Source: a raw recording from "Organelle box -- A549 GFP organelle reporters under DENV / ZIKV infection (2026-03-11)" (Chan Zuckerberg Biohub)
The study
Live A549 human lung adenocarcinoma cells, each well carrying one GFP-tagged organelle marker, were imaged in 3D every 6 h on a spinning-disk confocal in two uninfected wells, a Dengue-virus-infected well and a Zika-virus-infected well. The collection lets one organelle marker be compared across these conditions.

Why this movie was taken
It is one field of an uninfected control well (B5), one of 17 uninfected fields with this marker (wells A5, B5). Left: GFP-tagged EDC4, a marker for P-bodies, as the archive's maximum projection, which may not span the whole cell depth; shown reduced in size at gamma 0.7 with fixed contrast, so the brightest parts can saturate. Right: label-free phase of the same field, one plane, reconstructed from brightfield. No virus was added to this well, and no nuclear or membrane channel is shown. Scale 0.353 µm per pixel. Only 4 frames, at 0, 6, 12 and 18 h after the first; cells can move, divide or detach unseen between them. Bleaching, drift and focus are uncorrected. Fields of one well may overlap and are not independent replicates.

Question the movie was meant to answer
Without virus, how do the EDC4 signal and the shape, number and position of the cells compare across the four time points?

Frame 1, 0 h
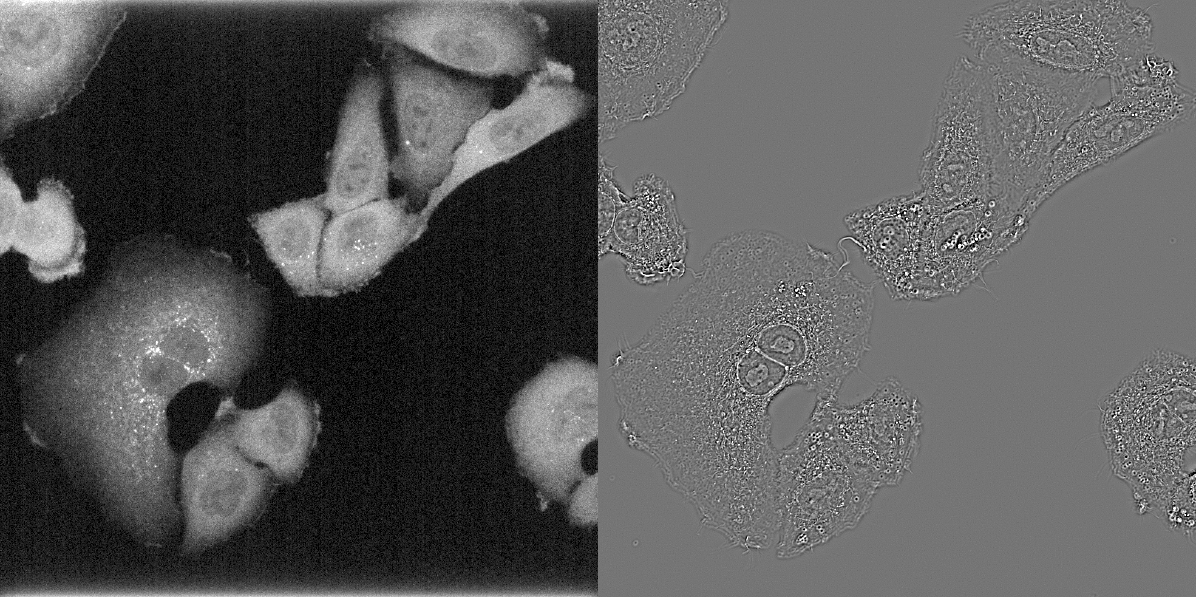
These A549 cells carry GFP-tagged EDC4, a scaffold of the mRNA decapping machinery. In other work, EDC4 links the activator DCP1 to the decapping enzyme DCP2, and it condenses with DDX6, XRN1 and untranslated mRNA into P-bodies, cytoplasmic granules that exchange with a soluble pool. Flaviviruses can disturb this system, so this virus-free well shows how much granules, cell shape and cell number vary on their own.

At the start, most of the tagged EDC4 appears to be soluble: GFP fills the cytoplasm of nearly every cell, and most cells hold only a few puncta. The exception is a very large, spread cell with two nuclei touching each other, probably from failed cytokinesis or fusion. Its many small puncta crowd around both nuclei and trail into the cell body. They fit P-bodies, but such dense perinuclear clustering could also include autofluorescent lysosomes or GFP being degraded there, and no second marker separates these. This cell's signal fades toward its edge, as expected where cytoplasm is thin, so dimness need not mean less EDC4.

The culture is sparse. About a dozen cells, some cut by the field edge, lie flat and attached with open substrate to spread into. Phase shows intact nuclei with nucleoli and no obvious rounded mitotic cell.

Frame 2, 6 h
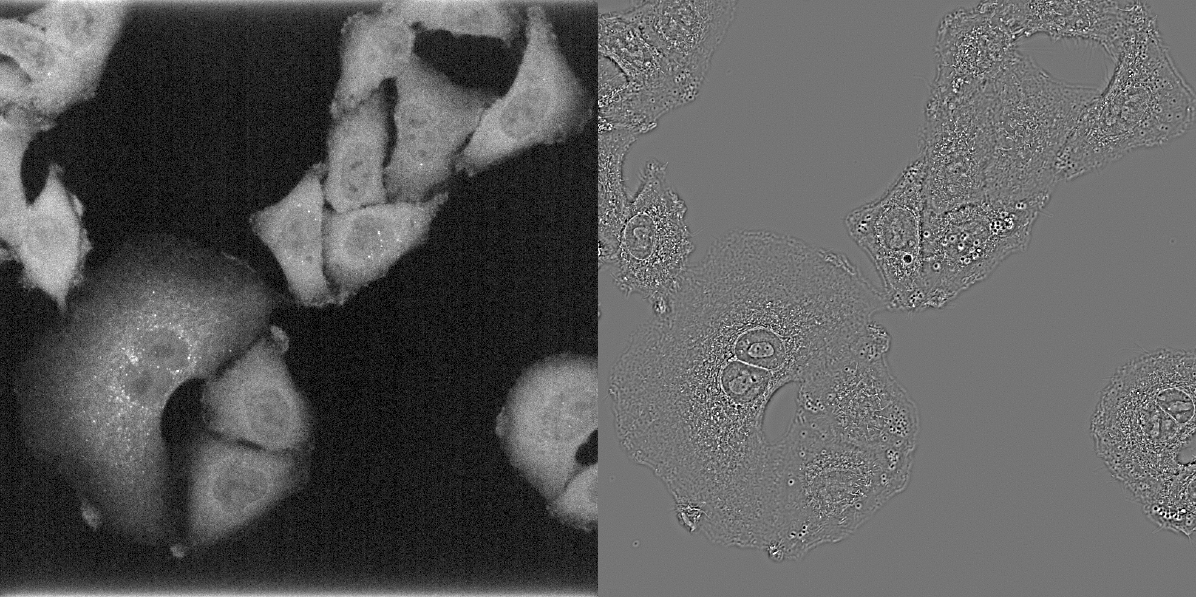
The cells have mainly remodelled their contacts and migrated, and one has possibly divided, while EDC4 keeps its mostly soluble distribution. The cell with a long tail along its neighbours has pulled it in and become broader and triangular, as expected when rear adhesions release and actomyosin contracts. Beside it, the slit already present between the upper cells has opened about sixfold, to roughly 480 µm², with fine fibres stretched across its rim where margins withdrew.

Above this gap, two cells now occupy the place of one large flat cell with a single oval nucleus. They fit daughters of a division between frames, which would also explain the widened gap and the fibres; entry of one from beyond the field edge is not excluded. Extra cells at the upper-left edge are equally ambiguous. The two small cells beside the binucleate giant have spread, closing the open bay against its flank.

The two lower cells of the cluster still carry a handful of puncta, now rearranged. Six hours is long enough for granules to move, fuse, dissolve and re-form, so individual ones cannot be matched. The giant keeps both touching nuclei and its perinuclear puncta, but those standing well above the cytoplasm have fallen by about a third, while its diffuse signal is down only about 5%. Uniform bleaching therefore does not explain it; fewer or smaller condensates, or slight defocus, could.

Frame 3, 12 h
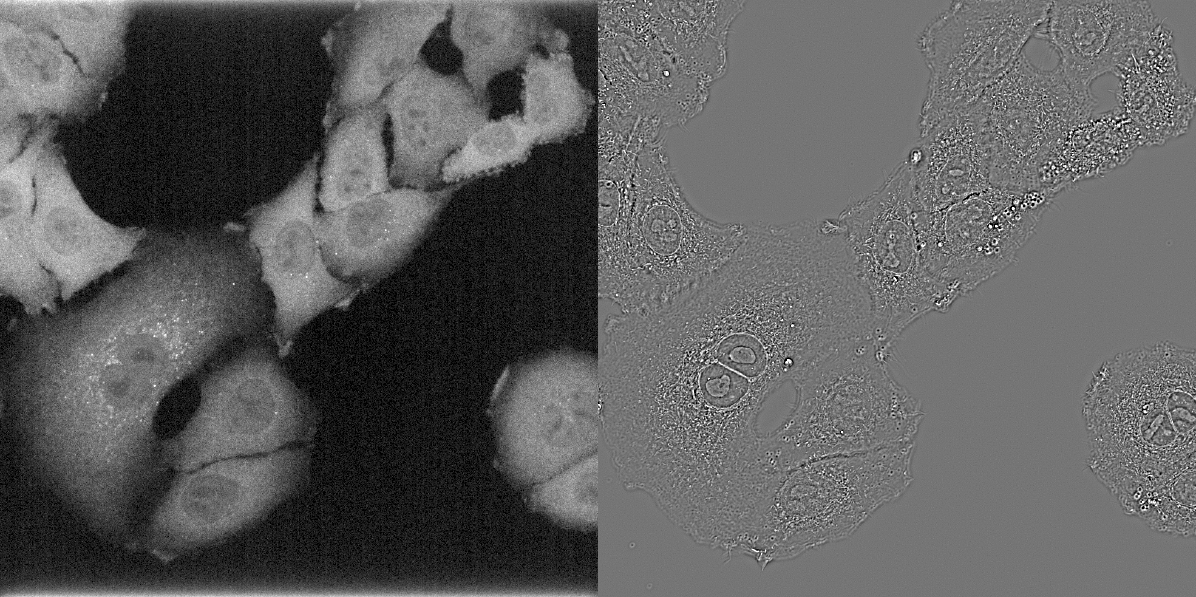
The A549 cells are closing space between groups, and one has probably divided. Where the large triangular cell stood at the cluster's outer edge, two smaller, brighter cells now sit end to end with ragged margins and dense, granular phase texture. They fit recent daughters still re-spreading: thicker cells put more soluble EDC4-GFP in the projected light path, so their brightness need not mean more protein. Mitosis itself fell between frames, so retraction of the triangular cell plus an arriving neighbour remains possible.

Beside them, the cell above the former gap has spread down into it, leaving two openings of roughly 120 to 140 µm² each. The narrow cell to the left has broadened along the giant's upper margin, while the cluster's lower-left cell has stretched down its opposite side. Both had touched the giant only at their tips; the giant now lies against both groups over long borders.

The giant keeps its paired nuclei, with puncta still around both and a cluster beside the upper one. Bright puncta are nevertheless fewer again, by roughly a quarter since 6 h, while its diffuse EDC4 falls only slightly. Smaller or fewer condensates would do this, as would a small focus change. Elsewhere EDC4 stays mostly diffuse, with few puncta per cell.

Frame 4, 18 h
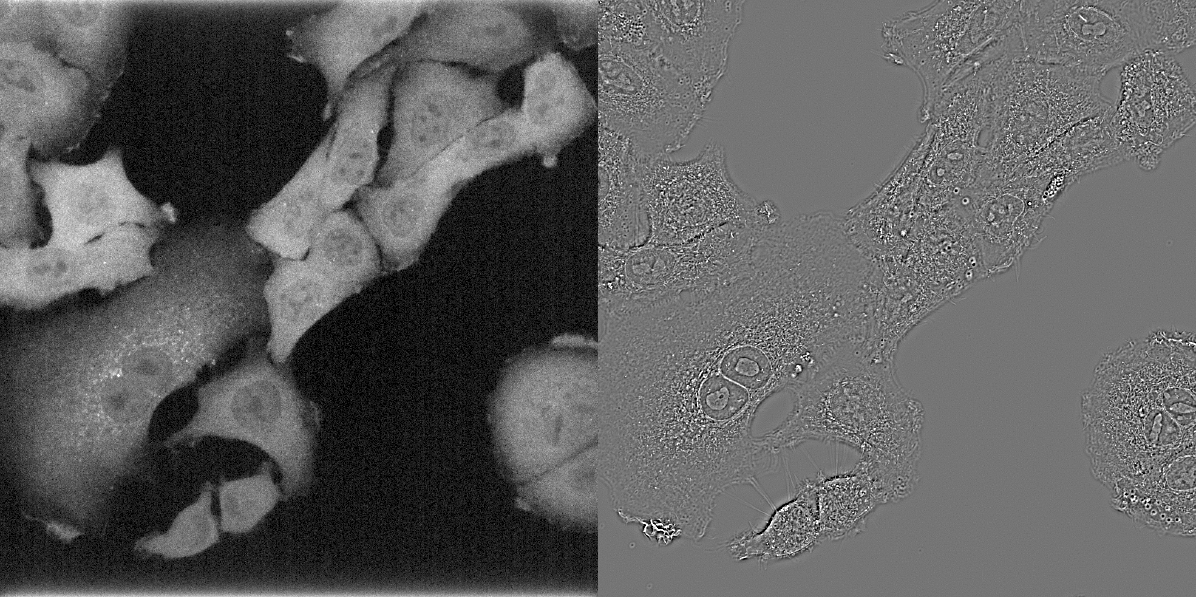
The A549 culture is now very probably proliferating. Below the giant, the flat lower neighbour has been replaced by two small, compact cells side by side, each with dense phase texture. Thin strands cross the newly opened space toward the cells left behind. They fit retraction fibres, which in other adherent cells stay anchored as the cell rounds for mitosis (PMC9106588). Division itself fell between frames; contraction plus an arriving cell is less likely.

In the strip beside the giant, which held three cells, there are now five nuclei, consistent with further divisions, though migration could contribute. The lowest two show no clear border between them, so they could be closely joined daughters or one binucleate cell. Of the earlier end-to-end pair, the inner cell has flattened and lost its ragged margin and coarse texture, while the outer remains compact and granular, as if the two were re-spreading unequally.

The giant has not divided: both nuclei still touch. Its perinuclear puncta persist but have thinned further, leaving the clump at the nuclear junction, there since the start, as the most obvious. Elsewhere EDC4 remains mostly soluble and puncta are sparser than at 0 h. Thus, over 18 h without virus, cell number and shape change strongly and the soluble EDC4 hardly at all, but detectable puncta decline, which a comparison with infected wells must allow for.

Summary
EDC4, a decapping scaffold, is known from other work to exchange between a soluble cytoplasmic pool and P-bodies. In these uninfected A549 cells it stayed mainly diffuse for 18 h, with few puncta per cell; the exception was a binucleate giant with many perinuclear puncta, which persisted but thinned. At 0 h the sparse cells were spread and attached. By 6 h a long-tailed cell had become triangular, a slit between the upper cells had opened into a wide gap, and two cells stood where one large upper cell had been. By 12 h the gap had partly closed, the giant bordered both neighbouring groups, and two compact, granular cells occupied the triangular cell's place. By 18 h another compact pair had replaced the giant's lower neighbour, with thin strands crossing the opened space. The last two pairs are probably daughters and the first possibly so; the population was very probably proliferating while it migrated and remodelled contacts. The giant kept two touching nuclei throughout. No mitosis was caught; any division fell between frames.

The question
The movie answers partly. All four frames show mostly diffuse EDC4, whose level in cells drops only about 10%. Puncta change more: those around the giant's nuclei standing at least 40% above the local cytoplasm number about 54, 38, 28 and 21. Puncta per cell area also fell between 0 and 18 h in two other uninfected fields examined, one from each well, so this is not peculiar to the giant. Uniform dimming alone does not reproduce the fall, but slight blur can, so dissolving or shrinking granules cannot be separated from focus or selective bleaching. Cell shape and position change strongly: compare the tailed cell at 0 and 6 h, gap closure at 6 and 12 h, and the lower neighbour at 12 and 18 h. Visible cells, including those cut by the edge, rise from about 14 to roughly twenty, by probable division plus entry from outside. True granule number, size and turnover remain unresolved, and one field cannot represent the well.

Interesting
1. The giant alone has dense perinuclear puncta. They could be P-bodies increased in number with cell volume or ploidy, or lysosomal autofluorescence. A second binucleate cell at the right edge has only a few, so two nuclei are not sufficient. That the puncta persist while thinning is clear; what they are is uncertain. DDX6 and LAMP1 co-staining, an untagged control and blocking mRNA synthesis, which dissociates P-bodies (PMC9987799), would test this.

2. The giant stayed undivided while its neighbours probably divided, and so did the right-edge cell, with two touching nuclei in all four frames. Failed cytokinesis followed by arrest is possible, but 18 h is shorter than the 22 h doubling time reported for A549 (PMC1368995), so remaining undivided is weak evidence. Confidence in binucleation is high, in arrest low. A nuclear label, a FUCCI reporter and imaging every few minutes over days would tell, and would separate failed cytokinesis from fusion.

3. The lower-right cell of the cluster holds large round vesicles in phase at 0 to 12 h; at 18 h a tight group remains at the strip's outer margin, with fewer beside the nucleus. Similar vesicles occur in other cells, including at the right edge. They could be lipid droplets, vacuoles or lamellar-body-like organelles, since A549 resembles type II alveolar cells. Confidence in their identity is low. Lipid dye and LAMP1 or ABCA3 labelling would identify them.

